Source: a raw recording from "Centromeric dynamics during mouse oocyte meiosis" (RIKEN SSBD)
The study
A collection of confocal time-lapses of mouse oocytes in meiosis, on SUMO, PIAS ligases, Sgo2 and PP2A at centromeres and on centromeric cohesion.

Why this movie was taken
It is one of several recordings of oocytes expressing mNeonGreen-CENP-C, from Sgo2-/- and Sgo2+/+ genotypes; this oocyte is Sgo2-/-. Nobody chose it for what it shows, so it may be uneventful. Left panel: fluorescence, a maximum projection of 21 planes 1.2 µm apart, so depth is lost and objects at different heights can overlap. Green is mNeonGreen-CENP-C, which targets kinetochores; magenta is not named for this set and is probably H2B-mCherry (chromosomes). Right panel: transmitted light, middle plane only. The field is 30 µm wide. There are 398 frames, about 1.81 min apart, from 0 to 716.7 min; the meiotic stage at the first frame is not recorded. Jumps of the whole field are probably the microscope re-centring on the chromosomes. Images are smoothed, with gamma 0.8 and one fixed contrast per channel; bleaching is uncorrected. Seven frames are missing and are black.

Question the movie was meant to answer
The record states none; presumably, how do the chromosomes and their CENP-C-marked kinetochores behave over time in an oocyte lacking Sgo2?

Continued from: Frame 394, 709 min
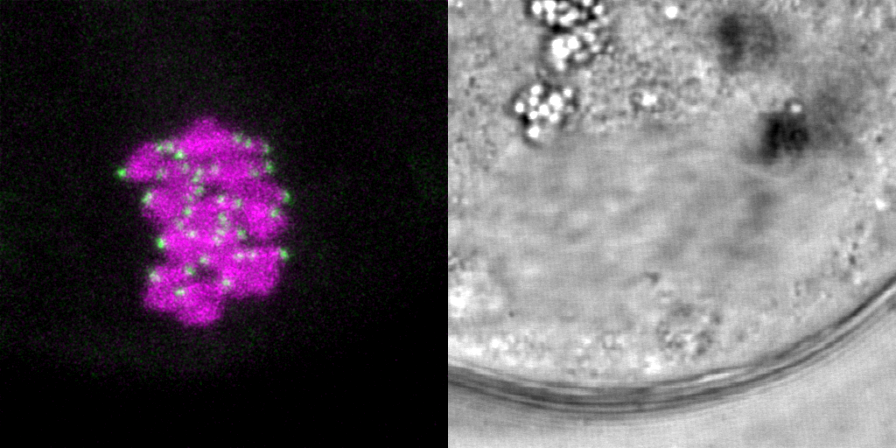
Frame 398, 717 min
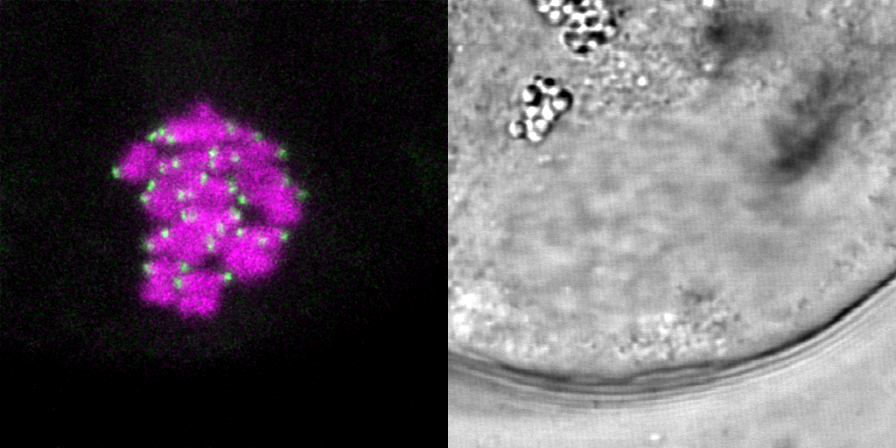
The spindle pulls the group further apart along its axis, and the recording ends without established anaphase I. The outermost kinetochores move from about 11 to 12–13 µm apart in 7 min. Bodies on one poleward side draw away from the interior, and by 717 min a gap about 1 µm wide opens among them. By 715 min a slanted row of CENP-C lines the interior side of this cleft. Separating homologs would trail their arms toward each other and lead with their kinetochores, so kinetochores facing the cleft fit staggered bivalents better than a dividing set. Chromatin still crosses much of the midzone, and the CENP-C spots still number about 40, as expected of 20 bivalents with sister kinetochores together. A similar widening at 621–626 min later eased, so this one may too, but the last frames could also be the first minutes of anaphase.

Farthest from the cortex, the CENP-C-tipped tongue stays out, and a thin cleft now sets it off from its tier. A displaced bivalent is likely, but an early-released homolog cannot be excluded.

After nearly 12 hours, unstable alignment with delayed or blocked anaphase is the main finding. One oocyte cannot attribute it to Sgo2 loss, and sister cohesion was never tested.

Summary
In a mouse oocyte in meiosis I, a bipolar spindle pulls homologs toward opposite poles while arm cohesin, held beyond crossovers, keeps them joined as bivalents. CENP-C marks the kinetochores that bear this pull. Sgo2, missing here, would normally protect centromeric cohesion once separase acts.

The bivalents were already under probable bipolar pull at 0 min. They spent about 300 min in a belt-like arrangement while the spindle, or the whole oocyte, apparently swung repeatedly, changing the projected CENP-C spacing. From about 316 min a side-on view showed staggered bivalents, not a thin plate. Alignment improved at 437 and 478 min, over part of the plate at 500 min, and most of all at 543–558 min, but each time it loosened again. Single bivalents and CENP-C-tipped tongues moved poleward and usually returned. The outermost kinetochores lay 10–12 µm apart from 361 to 395 min, mostly 8–10 µm from about 470 to 570 min, then 10–11 µm from 630 min and 12–13 µm at 717 min. Chromatin never divided into two sets, so anaphase I was not established.

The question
The movie answers this partly. In this Sgo2-/- oocyte, the kinetochores appear able to attach to the spindle and pull bivalents lengthwise, yet the bivalents do not hold a thin, stable plate. The 361, 500, 664 and 717 min frames show kinetochores remaining inside the mass while others line its faces, and no lasting gap crosses the midzone. Roughly 40 CENP-C spots persist in the side-on view, as expected of 20 bivalents whose sister kinetochores stay together, so sisters have not come apart wholesale before anaphase.

It does not show whether centromeres lose cohesion without Sgo2, because that needs anaphase I. Single CENP-C doublets could be split sisters or overlapping neighbours. Other recordings of the study give context. Two Sgo2+/+ oocytes divided about 240 and 318 min into their recordings. One Sgo2-/- oocyte divided at about 444 min and later showed what look like scattered single chromatids, as expected when centromeric cohesion is lost. Two more Sgo2-/- oocytes from the same set as this one had not divided by 717 min. This fits other work, in which oocytes lacking Sgo2 often failed to activate the anaphase-promoting complex (PMC3816256). Starting stages are unknown and the oocytes few. A Sgo2+/+ plate also reached about 10 µm deep before dividing, so neither the stagger nor the delay can be attributed to Sgo2 loss from these movies.

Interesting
1. Tongues tipped by CENP-C advance about 2 µm and often retreat (482–578, 603–621 min). Attachments may be released and remade, or poleward pull may fluctuate. I am fairly confident of the reversibility, not of the cause. Tracking kinetochore pairs in 3D with labelled microtubules, in both genotypes, would test this.

2. The group narrows and then spreads again along the spindle: the chromatin is about 7 µm deep at 543–558 min and 11–12 µm at 717 min. Renewed stagger, spindle lengthening, gradual loosening of arm cohesion or the first minutes of anaphase are possible; rotation may contribute. Because the group was also wide at 361–395 min, confidence in loosening is low. The original z-stacks, cold-stable microtubule staining and Rec8 staining could separate these, and a checkpoint (Mps1) inhibitor would show whether the checkpoint holds back anaphase.

3. From 361 min the spindle lies roughly parallel to the nearest visible cortex, without clear pole-first migration. In the transmitted-light plane the distance from chromosomes to cortex falls only from about 13.5 µm at 428–530 min to about 12.5 µm after 579 min. Migration may be delayed, but the partial field and possible oocyte rolling keep confidence low. Whole-oocyte imaging of spindle and actin would test it.

